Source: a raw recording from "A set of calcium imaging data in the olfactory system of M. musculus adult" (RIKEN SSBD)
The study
The authors use in vivo two-photon GCaMP imaging at several levels of the adult mouse olfactory system, from sensory neurons to mitral/tufted cells, to compare activity during nasal airflow and during odors at several dilutions.

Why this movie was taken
It is one trial of a concentration series that also includes 'Pna' (probably phenethylamine) and blank trials. The odor is octylamine 1:8100 (read from the file label). The mouse is tracheotomized, with artificial sniffing, one cycle per 0.6 s (inferred). GCaMP3 is in mitral/tufted cells of the olfactory bulb, probably dendrites in glomeruli (inferred). Both panels show the same 509 x 24 µm strip, 0.66 µm per movie pixel. Top: fluorescence in gray, lightly smoothed. Bottom: dF/F against the mean of 48-53 s, 4 µm blur: black no change, red +30%, yellow +80%, white +150% or more, blue -25%, cyan -50%. 207 frames, 0.106 s apart, each the mean of 3 scans, from 48.0 to 69.8 s of a 73 s recording. Stimulus times are not recorded; odor onset near 55 s is inferred from sampled trials of the series. No motion or bleaching correction; detector offset not subtracted.

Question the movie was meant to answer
Does fluorescence in this strip change during the octylamine trial, and if so where, when and in which direction?

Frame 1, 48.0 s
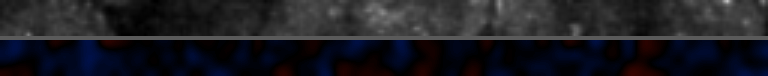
The strip most likely crosses several olfactory bulb glomeruli, where mitral and tufted cells spread their apical dendritic tufts to meet sensory axons. Each glomerulus normally gathers axons from sensory neurons sharing one odorant receptor. Those axons release glutamate onto the tufts, and calcium enters through glutamate receptors and voltage-gated channels. GCaMP3 brightens as it binds that calcium, so it reports depolarization and spiking, smoothed over hundreds of milliseconds. Periglomerular and short-axon cells inhibit the tufts, so odor can also lower calcium where the cells were tonically active. Artificial sniffing draws air through the nose every 0.6 s, and airflow alone can drive some sensory neurons, to a degree that varies with their receptor [PMC13116878]. The trial asks whether dilute octylamine, an amine, recruits or suppresses particular glomeruli here; in the dorsal bulb, the most amine-sensitive glomeruli are those fed by trace amine-associated receptors [PMC6056506].

The dendrites are now in their pre-odor state. Resting GCaMP3 fluorescence marks broad stretches of mottled neuropil with small bright spots. Narrow dark gaps are probably glomerular borders or vessels, but the widest dim zone is mostly a faintly labelled glomerulus, since 'Pna' excites it within sharp borders in a sister trial. I call the neuropil outside that zone the near end, and the opposite edge of the strip the far end. Activity shows only faint, scattered rises and dips, with no whole glomerulus standing out. These are probably photon noise, perhaps with some sniff-linked calcium; this moment also belongs to the baseline, so values near zero are expected.

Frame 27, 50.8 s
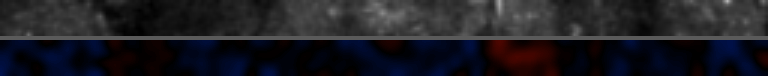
Mitral and tufted dendrites already follow the airflow before the inferred odor onset. Calcium at both ends of the strip, and in the broad mottled block on the near side of the thin bright process, rises and falls together by about 5% every 0.6 s, matching the artificial sniff cycle; peaks fall near 49.4, 50.0 and 50.5 s. At 50.8 s, while those territories are in a trough, a different block about 45 µm wide, beyond the process, brightens by about 5% and stops close to its own resting-fluorescence borders. That block shows almost no 0.6 s rhythm.

Photon noise would not keep time or respect borders. Sniffing probably drives the rhythmic glomeruli through mechanosensitive axons; in other work airflow evoked responses in about half of glomeruli [PMC13116878]. The isolated rise instead suggests a spontaneous burst, spread among sister cells by dendritic glutamate and gap junctions. Tissue pulsing with each sniff could add to the shared rhythm, but hardly to one block out of phase. An octylamine response must exceed or outlast both kinds of event.

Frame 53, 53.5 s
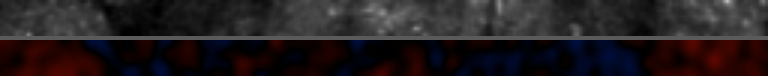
Mitral and tufted dendrites keep pulsing with the airflow, and no sustained response has begun, as expected before the inferred odor onset. Both ends and the broad block beside them in rhythm rise together near 51.2, 51.7, 52.3 and 53.0 s, and fall together between, as at 52.1 s, within about 8% of their mean. The block beyond the thin bright process has lost its calcium rise by 51.2 s and then varies by only about 2%, out of step with the others. At 53.5 s both ends rise again by about 5%, while the dim tissue beside the far end dips slightly.

The shared timing points to a common drive, most simply sensory input evoked by each artificial inhalation, with the silent block fed by axons that respond little to airflow. Pulsing that moved the whole tissue would be expected to touch every block, so the selective rhythm, stopping near resting-fluorescence borders, favors glomerular activity. Small focus changes within each sniff could still contribute.

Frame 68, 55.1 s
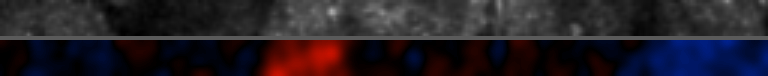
Octylamine has probably reached the nose: between 55.0 and 55.1 s, close to the inferred onset, one dendritic territory departs from the airflow rhythm. In a block about 50 µm wide, between the widest dim zone and the broad mottled block, mitral and tufted tufts gain about 15% on average and over 20% at a bright spot near one edge. Until then this block followed the sniffs only faintly. The rise stops at its resting-fluorescence borders while the adjoining neuropil stays near baseline, as expected if sensory axons of one receptor type excite one glomerulus.

At the far end, dendrites over about 90 µm fall to 7 to 9% below their mean, when the sniff rhythm would normally be turning upward from its trough. That requires ongoing calcium entry beforehand, so octylamine may have removed airflow-evoked activity there, through weakened sensory drive or through periglomerular or short-axon inhibition. The dip only modestly exceeds earlier troughs of about 6%, and a blank trial's troughs reach 8%, so suppression is tentative.

Opposite signs argue against a uniform focus shift. Until 54.8 s the tissue showed only airflow-sized swings.

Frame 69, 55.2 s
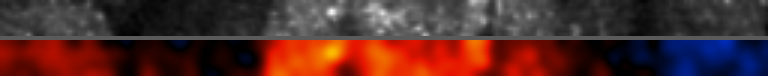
Octylamine now probably excites a second, larger group of dendrites: in one 0.1 s step, the broad neuropil beside the leading block goes from near baseline to about +35%. The active territory spans about 150 µm and ends sharply at the thin bright process, with a weaker gain of about 17% beyond it. The leading block climbs to about +40%, and its bright spot to about +60%.

Because the newcomer rises across its whole width at once, with no front creeping outward, its tufts were probably driven together by their own sensory axons during one artificial inhalation. The leading glomerulus may simply receive stronger, earlier or more sensitive input; the same order recurs in a sister trial with more concentrated octylamine, so it is a property of the circuit or its receptors. Excitation passed on through short-axon cells remains possible.

The near-end dendrites rise about 17%, twice their largest airflow swing, so odor probably reaches them too, in the same step although a wide dim zone separates them from the others. The far end stays about 9% below its mean for a second sample, when it should be climbing with the sniff.

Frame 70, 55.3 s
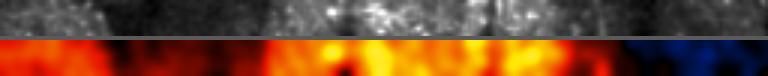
Octylamine-evoked excitation now reaches a third group of dendrites, so the response probably spans several glomeruli. The roughly 45 µm block beyond the thin bright process jumps from about +18% to +65 to 70% in 0.1 s, and the gain falls off steeply at its outer edge. GCaMP3 is itself slow to brighten, so such a jump probably reflects a synchronized spike burst and calcium entry in many sister tufts.

The second block, at about +65%, has overtaken the leading one, whose average is just above +50% although its bright spot is higher. A small spot between them stays low, consistent with a border separating two glomeruli.

The blocks have risen in order along the strip, so a relay through short-axon cells cannot be dismissed. Yet each rises across its width, and the near end, on the other side, climbs in step with the second block to about +37%, across a dim zone that gains only about 11%. Different sensory latencies within one inhalation fit this better. The far end remains about 5% below baseline, slightly less than before.

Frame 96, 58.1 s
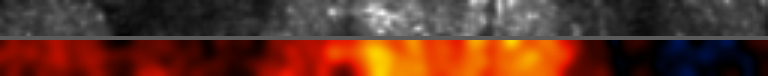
Octylamine now drives calcium in bursts locked to the 0.6 s sniff cycle, riding on a sustained elevation that has lasted about 3 s. The second and third blocks gain strongly from the first inhalation to the second, from about +65% to nearly +100% and from about +85% to +130% at 55.9 s, then fall and rise with each sniff. GCaMP3 decays over roughly 150 ms from high calcium [PMC4429559], so part of the level between bursts is carry-over.

From then on the glomeruli age differently. The leading block's peaks shrink sniff by sniff, from about +80% at 55.8 s to +45% at 57.6 s, the third block's decline slowly to about +110%, and the second block's stay above +90%. The leading block also peaks about 0.1 s earlier in every cycle. An early, quickly adapting input would explain both features, as would periglomerular inhibition local to that glomerulus. The troughs at 56.3 and 58.1 s are sniff troughs, shared with the near end.

The far end is still about 8% down at 55.7 s, then resumes its sniff rhythm, reaching about +12% at 57.2 s and dipping below rest at 58.1 s. Its suppression thus lasted only the first inhalations.

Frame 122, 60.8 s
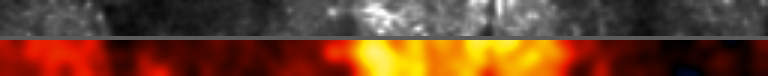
Octylamine-driven bursts continue with each artificial inhalation, about 6 s after onset, while their size ebbs at different rates. The second block holds best, with peaks from about +90% to +85% and troughs near +50%; the third block's peaks fall from about +105% to +76%. The near end pulses with them at about +30 to 40%. A drive shared across glomeruli and repeating every 0.6 s fits pulsed sensory input.

The leading block keeps pulsing too, but weakly: its peaks fade from about +38% at 58.2 s to +25% at 60.5 s, and its troughs reach about +7%, close to rest. Its pulses still come about 0.1 s early, so it is already falling while its neighbours climb. Its tufts are therefore still driven by every sniff, only less each time, as receptor adaptation or feedback inhibition within that glomerulus would produce.

The far end swings only about 5% either side of baseline, as it did with airflow alone. Neither lasting suppression nor clear excitation by octylamine is evident there now.

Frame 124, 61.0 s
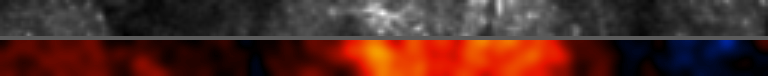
Mitral and tufted dendrites are now in the trough between two inhalation-driven bursts: calcium falls along most of the strip within 0.2 s. The second block drops from about +73% to +40% and the third from about +65% to +37%, still well above rest, so octylamine-evoked excitation is paused rather than over. The near end falls from about +26% to +11%, and the leading block from about +15% to +8%.

Roughly halving this fast is near what GCaMP3 can follow, since its decay constant is about 150 ms from high calcium [PMC4429559]. Calcium entry probably slowed sharply while pumps and exchangers cleared the dendrites.

The far end slips only from about +4% to 3% below baseline in the same steps, which is its ordinary sniff trough and needs no octylamine-evoked inhibition. A small focus shift could add to such a common fall, though the dim tissue between blocks changes less.

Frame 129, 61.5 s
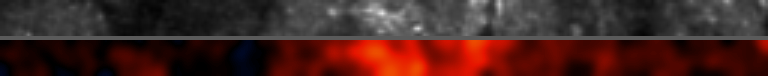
Mitral and tufted dendrites of the second block fire again with the next inhalation, while other glomeruli miss it. The second block climbs to about +60% at 61.2 s and falls to about +30% by 61.5 s. The leading block joins with a pulse of about +25%, so its input is reduced but not lost.

The block beyond the thin bright process shows no pulse: it slides from about +37% to +25% at 61.2 s and about +12% by 61.5 s. The near end barely lifts, to about +12%, and then sinks toward rest. Fading odor would silence less sensitive glomeruli first, so the stimulus is probably ending; adaptation or local inhibition could add to this.

The far end and the dim tissue beside it do the opposite, rising together to about +16% at 61.3 s, the far end's highest level so far, before easing to about +8%. An odor-offset response or release from suppression would fit. Trials with 'Pna' show a larger far-end rise at this time and the blank shows none, so it accompanies odor removal rather than airflow alone.

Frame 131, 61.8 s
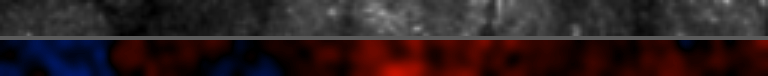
Octylamine-evoked calcium is ebbing in the second block, where mitral and tufted dendrites fall from about +30% to +10% within 0.2 s. Only a small bright spot stays near +20%. The edge beside the thin bright process loses its calcium fastest at first, so tufts within this block are not uniformly driven. The leading block slips close to rest, and the block beyond the process falls from about +12% to +6%.

The last burst peaked near 61.2 s, so one 0.6 s airflow cycle later another should be appearing, yet calcium is still falling. A weakened inhalation response, from fading odor, adaptation or inhibition, is likely.

The near-end dendrites cross from just above rest to about 5% below it, and the deficit stops at their resting-fluorescence border. The far end instead stays slightly raised, at about +3 to 7%. The two ends, which pulsed together before the odor, have thus separated, which a shared loss of airflow or a uniform focus shift would not produce.

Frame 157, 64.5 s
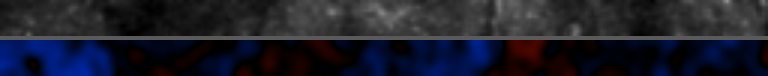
Octylamine-evoked excitation has ended: second-block dendrites reach rest by 62.2 s, about 7 s after onset, then settle about 5 to 8% below it, with one small bright spot raised until about 63 s. The near end sits lower still, 7 to 11% down. In both, the airflow rhythm has almost vanished: near-end swings shrink from about 5% before the odor to under 1%.

The far end goes on swinging by about 4% every 0.6 s around baseline, so air is still flowing. The glomeruli that octylamine drove have thus probably lost their airflow-evoked input, not merely calcium. Adaptation of their sensory neurons would explain this, as it does longer odor habituation in other work [PMC4585128]; presynaptic inhibition could also. A blank and 'Pna' trials keep the near-end rhythm, while stronger octylamine abolishes it, so bleaching or focus drift is unlikely to be the main cause.

The leading block does the reverse. Previously almost silent to airflow, it pulses within its borders near 62.5, 63.0, 63.7 and 64.3 s, up to about +13%. Traces of odor in each inhalation may still excite this early-responding glomerulus, or local inhibition may have eased. Beyond the thin bright process, calcium stays within about 4% of rest.

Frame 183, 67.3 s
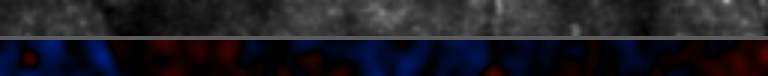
The near-end and second-block dendrites remain below their pre-odor level with no renewed octylamine-like burst, but the airflow rhythm is beginning to return. Near-end tufts stay 7 to 10% down until 65.9 s, then lift with successive sniffs near 66.2, 66.8 and 67.3 s to within about 3% of baseline, falling back between; one small bright spot there stays near rest throughout. Second-block tufts stay about 4 to 8% down, with weak swings, about 5 s after their excitation ended. Slow recovery of adapted sensory neurons fits this gradual return better than bleaching, which would not reverse. Fading presynaptic inhibition is possible too.

The far end keeps its usual swings of about 4%, around a level about 4% low, and reaches slightly above baseline by 67.3 s. A blank trial shows a similar far-end sag without odor, so this deficit need not be an effect of octylamine.

The leading block's sniff-timed pulses shrink to about +6% at 64.9 to 65.0 s and are gone by about 66 s, as expected if the last odor traces clear or inhibition returns to normal. The block beyond the thin bright process stays near rest.

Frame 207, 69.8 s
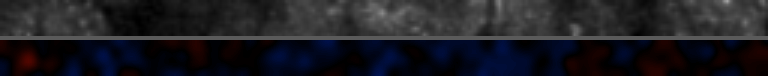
Mitral and tufted dendrites settle into airflow-sized swings, with no further octylamine-like burst. The near-end tufts again pulse every 0.6 s, peaking near 67.4, 67.9, 68.6, 69.2 and 69.7 s, and the peaks now reach baseline, while troughs still fall to about -6%. Their swing is about 3%, roughly two-thirds of its pre-odor size, so airflow-evoked input is recovering but incomplete about 8 s after octylamine excitation faded.

Second-block tufts pulse in the same rhythm at about two-thirds of their earlier size, between about -8% and just below rest, never clearly exceeding it. Adapted sensory neurons, recovering slowly, would leave weaker airflow responses and a lower mean; lingering inhibition is an alternative, and some bleaching remains possible.

The far end swings between about -7% and +6%, close to its pre-odor rhythm, so it shows little lasting effect. The dim tissue beside it rises to about +6% near 69.2 s, within ordinary variation. The leading block and the one beyond the thin bright process are again nearly flat, as they were before the odor.

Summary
Sensory axons excite mitral and tufted dendrites within glomeruli, local interneurons restrain them, and GCaMP3 reports the resulting calcium. Before the odor, both ends and the second block pulsed by about 5% every 0.6 s with the artificial sniffs; the leading and third blocks hardly did. At 55.1 s calcium rose about 15% in the leading block, about 50 µm wide, while far-end dendrites dipped about 8%. The second block and near end joined at 55.2 s, and the third, beyond the thin bright process, surged at 55.3 s. All then burst with each inhalation. The leading block peaked near +80% at 55.8 s and faded to about +25%; the third reached +130% at 55.9 s and declined slowly; the second held peaks of +85 to 100% until 60.8 s. At 61.2 s only the second and leading blocks still pulsed, and the far end rose briefly to about +17%. By 62.2 s excitation was over. The near end and second block then sat about 5 to 10% below rest with almost no sniff rhythm, which returned partly by 69.8 s.

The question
Yes: fluorescence changes in both directions. Three neighbouring blocks in the middle of the strip increase from 55.1 to 55.3 s and pulse with the sniffs for about 6 s, until 61.2 to 62.2 s; the near end rises more weakly, to about +58%. Attribution to octylamine is strong: the blank trial lacks this response, the 'Pna' trials drive a different pattern, and octylamine at 1:2700 repeats the pattern and its order. Decreases are smaller. The far end loses about 9% only during the first inhalations, which also recurs at 1:2700, but its level drifts in the blank, so this is tentative. The near end and second block fall below rest after the odor, which also recurs at 1:2700 and is absent from the blank. Onset time itself remains inferred.

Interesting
1. Neighbouring blocks start within about 0.2 s but adapt differently: the leading block pulses about 0.1 s early in each sniff and fades fastest. Different receptor inputs, adaptation or local inhibition could explain this. The separation is clear, the cause uncertain. Imaging sensory axons and dendrites together, with sniff timing recorded, would help.

2. After octylamine, the near end and second block nearly lose their airflow rhythm while the far end keeps its own. Air was therefore still arriving, so adaptation of the sensory neurons, or presynaptic inhibition of their axons, is likely. Confidence in the loss is high because the stronger octylamine trial repeats it; confidence in the mechanism is moderate. Imaging the axons after the odor, with and without GABA-B block, would separate these.

3. The far end misses its sniff peaks at odor onset, then rises at odor end, with a larger rise in 'Pna' trials and none in the blank. Suppression followed by release, or a true offset response, could do this. Confidence in the offset rise is good, in the onset dip moderate. Recording the stimulus and varying odor duration would test it.

